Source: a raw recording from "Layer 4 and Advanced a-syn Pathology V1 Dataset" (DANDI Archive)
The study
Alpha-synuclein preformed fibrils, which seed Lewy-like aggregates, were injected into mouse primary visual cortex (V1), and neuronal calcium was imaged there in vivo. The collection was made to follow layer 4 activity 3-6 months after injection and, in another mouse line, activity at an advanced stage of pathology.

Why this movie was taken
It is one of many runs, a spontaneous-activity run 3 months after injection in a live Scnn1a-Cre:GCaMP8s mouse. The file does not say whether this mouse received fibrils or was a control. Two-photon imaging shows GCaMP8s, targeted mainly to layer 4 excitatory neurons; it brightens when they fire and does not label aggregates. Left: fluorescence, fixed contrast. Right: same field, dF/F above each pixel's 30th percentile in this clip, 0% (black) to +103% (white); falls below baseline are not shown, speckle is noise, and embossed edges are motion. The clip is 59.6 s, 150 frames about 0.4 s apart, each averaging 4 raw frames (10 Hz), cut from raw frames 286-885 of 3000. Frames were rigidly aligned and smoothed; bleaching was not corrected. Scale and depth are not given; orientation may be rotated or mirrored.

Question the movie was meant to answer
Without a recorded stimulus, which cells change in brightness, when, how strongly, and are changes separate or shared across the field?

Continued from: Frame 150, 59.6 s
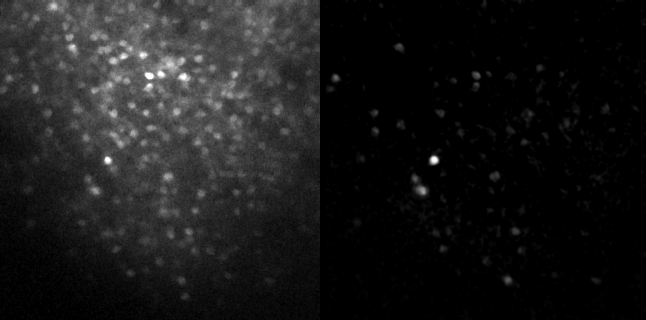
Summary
Excitatory neurons of V1, mainly layer 4, combine thalamic and recurrent cortical input. Spiking admits calcium, which GCaMP8s reports as brightening that fades once firing slows. Over this minute a changing minority was active, largest at the start: of 116 somata followed, about 20 stood more than 30% above their surroundings in the first 5 s, about 12 at 10-15 s, 7-10 at 20-35 s and 3-5 after 39 s, though slow focus drift may contribute. Early on, neurons started and stopped individually (0-10 s), then several rose in close succession at 10.4-11.6 s, and others during a shared lift at 14.4-15.2 s. One side mid-field neuron stayed at the display ceiling until about 19 s. As it dimmed, small mid-field groups jumped together within 0.4 s (20.4 s) and a neuron beside the bright cluster began climbing. It stayed at or near the ceiling until about 39 s, remained raised with a second peak at 50.0-50.8 s, and reached baseline only near 55.6 s. The field was quietest at 40.0-40.4 s, after an earlier low at 22-26 s, recovered through dispersed activity at 44-46 s, dipped again at 50.4 s, and recovered regionally from 51.2 s. The side neuron resumed from about 47 s and held its firing to 59.6 s. Haze rose and fell repeatedly, often without matching somatic recruitment; it may combine neuropil input with motion or focus shifts.

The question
Partly answered. Somatic changes were mostly separate: the sets clearly active at 16.4, 34.4 and 45.2 s shared no members, and once local background was removed, frame-to-frame changes were almost uncorrelated between cells, near or far. Bursts lasted from about a second to many seconds. The strongest reached or exceeded the +103% ceiling, so their peaks and rate changes are hidden. Small groups sometimes rose close together (10.4-11.6, 20.4 and 51.2-52.4 s) and then decayed individually. Shared background lifts (15.6, 32.0, 34.8, 44.4, 46.0 s) and widespread lows (22-26, 40.4, 50.4 s) are clear. Quiet somata followed these changes at about 85-90% of the neuropil's size, and similar swings occur in other runs of this dataset, including another mouse and a visual-stimulation run, so neuropil activity cannot be separated from optical contamination, motion or focus shifts. Spike counts, behavioural causes and any effect of synuclein are not answered.

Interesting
1. The side mid-field neuron and two lower neighbours are elevated early (0-17 s) and again after 47 s, but absent at 20-45 s. They may form a locally coupled group or share slow input. They follow the same slow epochs (r about 0.8), but the frame-to-frame changes of the side neuron are nearly independent of its neighbours' (r below 0.1, with its ceiling hiding some). Confidence is low to moderate, because common focus drift or scattered light could mimic this. Test: neuropil-corrected correlations over all 3000 frames, compared with time-shuffled traces and axial position.

2. The neuron beside the bright cluster goes from a dark spot at 0.0 s to a signal raised continuously for about 35 s (19.2-55 s), roughly half of it near the ceiling. This could be a prolonged high-firing state or disturbed calcium handling. I am confident of the sustained signal, not its cause. Test: targeted electrophysiology with imaging, comparing episode durations in fibril and control mice.

3. Some somata stay dark while haze rises (34.8, 44.4, 46.0 s). Some barely change as their surroundings brighten, others rise almost as much but from below their own baseline, and one fires strongly by 37.2 s. They may receive little of the shared drive, or be inhibited, or simply be between bursts. Confidence is low, because motion contributes. Test: a structural reference channel for axial correction, with pupil and running records.

